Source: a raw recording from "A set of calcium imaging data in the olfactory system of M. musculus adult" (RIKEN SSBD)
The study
In vivo two-photon GCaMP imaging of the adult mouse olfactory system (sensory neuron cell bodies, their axon terminals in glomeruli, and mitral/tufted cells), comparing activity during different nasal airflows and during odors at several dilutions.

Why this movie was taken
It is one trial of many, not chosen for what it shows. It films mitral/tufted cells of the olfactory bulb (dendrites in glomeruli, inferred) with octylamine 1:100 and periodic airflow, one artificial sniff per 0.6 s; these are inferred from file labels and, for the airflow, also from the series' signals. Other trials use continuous airflow. GCaMP variant and genotype are not given. Both panels show the same 509 x 24 µm strip, 0.66 µm per displayed pixel. Top: gray fluorescence, lightly smoothed. Bottom: dF/F against the mean of 47-52 s, blurred: black no change, red +30%, yellow +80%, white +150% or more, blue -25%, cyan -50%. There are 207 frames, 0.106 s apart, each the mean of 3 scans, from 47.0 to 68.8 s of a 76 s recording. Odor onset, about 54 s, is inferred from other signals in the series; offset and sniff times are not recorded. Motion and bleaching are uncorrected.

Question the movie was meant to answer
Does fluorescence along the strip change around the odor period or with the airflow rhythm, and if so where, when and in which direction?

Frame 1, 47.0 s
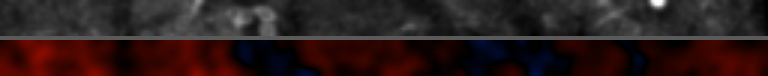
Mitral and tufted cells are the output neurons of the olfactory bulb. Each typically sends one apical dendrite into a single glomerulus, where axons of sensory neurons sharing one odorant receptor release glutamate onto it, while periglomerular and granule interneurons supply inhibition. GCaMP brightens as calcium enters through voltage-gated channels and glutamate receptors, so it reports depolarization and spiking indirectly and with a lag. Mouse glomeruli are roughly 50-100 µm across, so this 509 µm strip could cross several, each with its own receptor input. The trial asks how these neurons respond to rhythmic airflow, which in other work can drive sensory neurons mechanically even without odor, and then to octylamine, an amine odorant.

The tissue is now in its pre-odor state. Dim neuropil fills most of the strip, with a brighter looped structure, thin oblique processes that are probably dendrites, and one very bright compact body, whose identity I cannot tell. Much of the neuropil sits modestly above its own baseline average, while the looped region and a stretch farther along sit slightly below. That could be a shared calcium rise from a recent sniff, but tissue motion or noise could also produce it, and one frame cannot show a rhythm. No region shows a strong, glomerulus-sized response.

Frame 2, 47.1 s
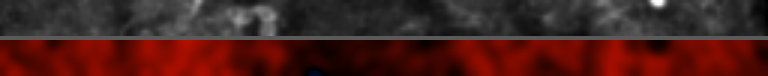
GCaMP fluorescence rises together across most of the strip within about 0.1 s, from near or slightly above baseline to roughly 15-20% above it. The stretch that had dipped farther along is now among the raised areas, so that dip was not lasting inhibition. The neuropil just beyond the looped structure stays close to baseline.

A rise this fast is compatible with calcium entering many mitral/tufted dendrites at once, as would happen if an airflow pulse excited sensory axons in several glomeruli. If so, the quieter stretch could be a glomerulus with weaker mechanical drive, or a gap between glomeruli. The looped structure gains fluorescence without moving, and the very bright body does not brighten with its surroundings, so a shift of the whole tissue in depth is a poor explanation. A sniff-driven response should fall and return about every 0.6 s, though breathing or pulsation could also be rhythmic. Octylamine is not expected yet.

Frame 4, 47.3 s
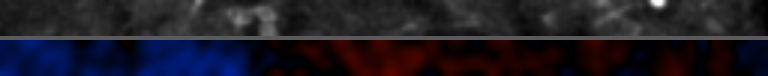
The shared rise reverses within about 0.2 s, and the strip does not fall in step. The neuropil on the near side of the looped structure drops first, from about 15-20% above its average to roughly 10% below it. The far stretch stays raised about 0.1 s longer before returning near baseline. The quiet neuropil just beyond the loop rises modestly as the near side falls and is still slightly raised, so it looks delayed, not simply weakly driven or a gap between glomeruli as I suggested.

If these are sniff responses, glomeruli may be peaking at different phases, as in other work, where input timing and periglomerular inhibition shift mitral and tufted firing. The baseline averages peaks and troughs, so the dip may be only a trough, not active inhibition. The fall is quick, but the very bright body keeps its fluorescence while the processes around it dim, so tissue tilting through the focal plane is unlikely and a fast GCaMP reporting real calcium clearance fits better. One cycle cannot say what sets the pace.

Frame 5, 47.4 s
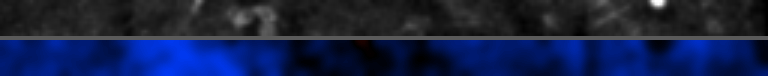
The decline now spreads to almost the whole strip, with the near-side neuropil still leading. Just before the looped structure, GCaMP fluorescence falls to roughly 20% below its average, and around the loop to 10-15% below, while the far stretch goes from near or slightly above baseline to about 10-15% below. The neuropil just beyond the loop loses its small rise but only returns to just below baseline, so it remains the latest or least modulated region.

Peak to trough took about 0.3 s, half an artificial-sniff period, which would suit mitral and tufted dendrites clearing calcium between airflow pulses, with regions at different phases. Granule or periglomerular inhibition could hasten the fall by curbing spiking, but nothing here shows it. The near-side swing of about 40% in 0.3 s asks for a fast indicator. The loop stands out more clearly only because the neuropil around it dims more than it does; its own fluorescence also falls, as a calcium change predicts. A rebound over the next 0.3 s would support a rhythm without settling its cause.

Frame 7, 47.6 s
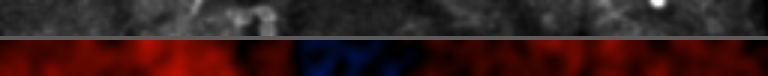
The mitral/tufted neuropil rebounds, completing roughly one cycle in about 0.5-0.6 s, close to the artificial-sniff period. The near end of the strip leads, already back around baseline while most of the strip is still below it. About 0.1 s later the near-side neuropil reaches roughly 15-20% above average and the far stretch about 10% above.

The neuropil just beyond the loop moves the opposite way, slipping to about 5-10% below average as the near end recovers, and it is still slightly below now. It therefore follows a similar rhythm, smaller and about 0.1 s late, which supports delay over absence of drive.

The next airflow pulse probably excites sensory axons again, with receptor-specific input timing or local inhibition setting each glomerulus's phase. The rise is a plausible speed for calcium entry, and processes around the bright body brighten while the body itself does not, as expected if calcium rises in dendrites. One rebound shows recurrence, not locking to airflow.

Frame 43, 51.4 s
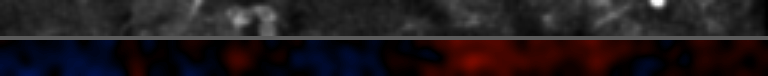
The mitral/tufted neuropil is still cycling about six sniff periods later, with much the same size and spatial order, so this looks like a steady pre-odor rhythm. Just before the loop, GCaMP fluorescence falls to about 20% below average and climbs to nearly 20% above within 0.2-0.3 s. The near end recovers first, and the units beyond the lagging patch peak only 0.05-0.07 s after it, so most of the strip is almost in step. The neuropil just beyond the loop swings only about 5% either way and lags by about 0.1 s.

That lagging patch spans roughly 70-85 µm, as expected if one glomerulus had its own input timing or inhibition. The very bright body stays near baseline while its surroundings dim, and structures hold their position, so tissue movement is not the source.

In two trials of the same strip under continuous airflow, the neuropil shows no such cycle before odor, although breathing and pulse should persist there. The rhythm therefore depends on pulsed airflow, which in other work excites sensory neurons through their sensitivity to air pressure (PMC8007577). It is the background against which octylamine must be judged.

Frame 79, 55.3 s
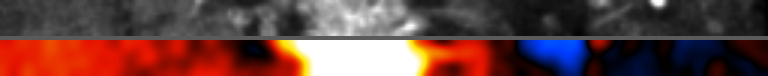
Octylamine has probably reached the epithelium, and the mitral/tufted neuropil now responds far beyond its pre-odor rhythm, with each glomerulus-sized region keeping its own timing. GCaMP fluorescence rises first just before the loop, at about 54.6 s, then at the near end, which peaks near +140-150% and falls to about +30-40% within 0.5 s. The stretch just past the lagging patch joins with the near end but reaches only about +55%. The lagging patch ignites about 0.3 s after the first region, exceeds +150%, and is still bright as the others fade. An oblique process at its edge, probably a dendrite, brightens with it.

Receptor affinity and local inhibition could set these delays. The far stretch only swings from below baseline to about +40% and back, while a narrow zone before it sinks to roughly 25% down at its core. That suggests suppressed firing, through periglomerular or granule cells or through reduced sensory glutamate, which accompanied nearly all suppressive mitral/tufted responses in one imaging study (PMC8059884).

Sharp, stationary borders and a steady bright body make movement an inadequate explanation.

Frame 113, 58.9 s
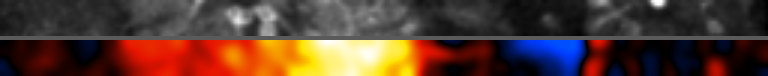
Octylamine now drives the glomerulus-sized regions sniff by sniff, and they have diverged in how they sustain it. The near end has almost returned to its pre-odor rhythm, swinging only between about -10% and +20%. Beyond a sharp border, the neuropil before the loop pulses about every 0.6 s between roughly +25% and +100%, so what I called the near side contains at least two functional units. The loop's rounded bodies, probably tufted-cell somata, also stay bright. The lagging patch has come down from well beyond +150% to about +100-140% with a shallow ripple, as if calcium entry outlasts each sniff.

Under continuous airflow the unit before the loop pulses at this pace only during the odor response, so its pulses here indicate that octylamine is still arriving. Receptor-specific adaptation, or inhibition growing in the near-end glomerulus, could therefore explain the different fates better than odor loss.

The narrow zone stays suppressed, about 25% down at its core, with its cycle roughly halved, consistent with lasting suppression. The far stretch still swings to about +35%, peaking 0.1-0.2 s after the near-side units, so sniff-like timing survives.

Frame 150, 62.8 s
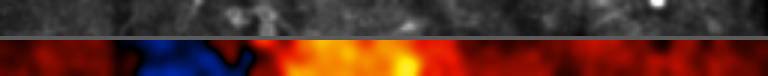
The octylamine drive switches off near 60.5 s, and the regions change state together. The unit before the loop misses its next pulse and falls from about +80% to below baseline within 0.4 s, then to about -35% by 61.8 s. The near end jumps to about +45% and resumes stronger sniff cycles, and the narrow zone escapes suppression. This is probably odor offset, since this unit gives ten odor-period pulses in each of four trials.

The lagging patch loses its excitation too, dropping to about +30% by 61.3 s, but then rebounds to about +100% at 62.4 s, cresting as the near end reaches its trough. A fall followed by a new rise means renewed depolarization, not calcium that was slow to clear.

The undershoot before the loop now runs from about -35% to near baseline, against -20% to +20% before odor. Its sharp border with the raised near end argues against bleaching. Interneuron inhibition, afterhyperpolarization or depressed sensory input could cause it; reduced glutamate drive accompanied most such suppression in one study (PMC8059884). The far stretch, between about baseline and +20%, keeps sniff-like timing.

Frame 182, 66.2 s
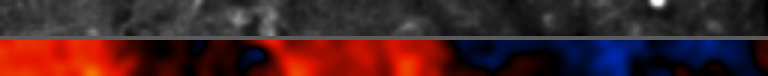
The octylamine after-response is winding down, and most mitral/tufted regions are back on a sniff-paced rhythm in the same order. The unit before the loop has escaped its undershoot, now swinging from about -10% to +30%, so that suppression was temporary. The far stretch cycles between about -10% and +15%, peaking 0.2-0.3 s after the near end, and the narrow zone shows a small rhythm. That delay is longer than before odor, when these regions were almost in step.

The lagging patch gives smaller and smaller sniff-timed crests after its rebound and has fallen to a nearly flat +20-30%. This decline over several seconds is far slower than its own fall near 60.5 s, so neither the indicator nor slow calcium clearance is a likely cause. Waning depolarization fits better; in other work glutamate input to some glomeruli also returns slowly after odor ends (PMC8059884).

The near end has not simply recovered: it cycles between baseline and about +40%, more than at 58.9 s. Waning inhibition or recovery from adaptation could strengthen its response to each sniff. Because neighbouring regions change in opposite directions, general bleaching cannot explain this pattern.

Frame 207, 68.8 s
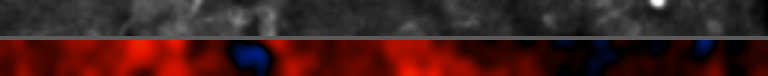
The mitral/tufted network has almost settled back into its airflow-dependent rhythm, and the glomerulus-sized regions now take turns more clearly than before odor. The near end peaks at about +30% and falls almost to baseline; the unit before the loop follows about 0.1 s later, swinging from about -10% to +30%. Structures hold their position while these regions move in opposite directions, so timed calcium entry explains the cycle better than one shared movement.

The lagging patch has relaxed to roughly +5-20% and its small ripple is back, cresting near the trough of the unit before the loop. Such slow recovery probably reflects waning depolarization or lingering odor. The loop itself stays slightly below baseline, from residual inhibition or slight focal drift.

The far stretch is near its trough when the near end peaks, lagging it by about 0.3 s, half a cycle, against about 0.05 s before odor. Octylamine thus left both a fading, region-specific calcium trace and a wider spread of sniff phases on a surviving rhythm, as if the recently driven glomeruli now answer each airflow pulse earlier or later than before.

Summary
Mitral and tufted cells receive sensory input through dendrites in single glomeruli, while local interneurons shape their firing. GCaMP reports the resulting calcium. From 47 to about 54.5 s, the neuropil cycled every 0.6 s, nearly in step except for a weakly modulated patch beyond the loop that lagged by about 0.1 s. From about 54.6 s octylamine excited the unit before the loop, then the near end, and about 0.3 s later the patch. The near end reached about +140-150%, the patch well beyond +150%, the far stretch about +40%, and a narrow zone sank to about -25% at its core. By 58.9 s the near end was back near its baseline range, while the unit before the loop pulsed with each sniff between about +25% and +100%. Near 60.5 s this drive stopped: that unit fell to about -35%, the near end rose, and the patch dropped to about +30%, then rebounded to about +100% at 62.4 s. By 68.8 s the rhythm dominated again, with the patch still slightly raised.

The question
Largely yes. Fluorescence rises from about 54.6 s, most in the near end, the unit before the loop and the patch beyond it, while a narrow zone falls (55.3 and 58.9 s). The response switches near 60.5 s, probably at odor offset, and the regions then change in opposite directions (62.8 s). Sharp, stationary borders and a steady bright body exclude movement or bleaching as the main cause. A 0.6 s rhythm is present before, during and after odor. Two trials of the same strip under continuous airflow lack it before and after odor but show 0.6 s pulses during odor, so the background rhythm depends on pulsed airflow and the odor itself seems to arrive in pulses. Exact sniff phase is unknown because sniff times are missing. The other periodic trial repeats the main pattern, but four trials of one strip say nothing about other animals.

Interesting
1. The patch beyond the loop falls within 1 s when the odor drive stops, then rebounds and fades over about 5 s. Slow calcium clearance cannot produce a second rise; renewed depolarization or lingering sensory input could. The rebound is larger in the other periodic trial, weaker in one continuous trial and absent in the other, so I am confident it happened but not of its cause. Record odor concentration with a photoionization detector, and image sensory axons in the same glomerulus.

2. The unit before the loop goes from strong sniff-locked excitation to a mean below its pre-odor level from about 60.8 s, returning to its pre-odor range by about 65 s. All four trials show an undershoot, so I am confident of it. Interneuron inhibition, afterhyperpolarization or depressed input could cause it; in other work most suppressed calcium responses came with reduced glutamate (PMC8059884). Image glutamate on these dendrites and silence local interneurons.

3. The near end leads the far stretch by about 0.05 s before odor, about 0.15 s during it and about 0.3 s afterward. The other periodic trial widens similarly, from about 0.1 to 0.3 s. Odor may leave glomeruli with altered receptor input or inhibition, shifting when each answers an airflow pulse. I am confident of the widening, not its mechanism. Log sniff times, follow it for longer, and compare a blank trial.

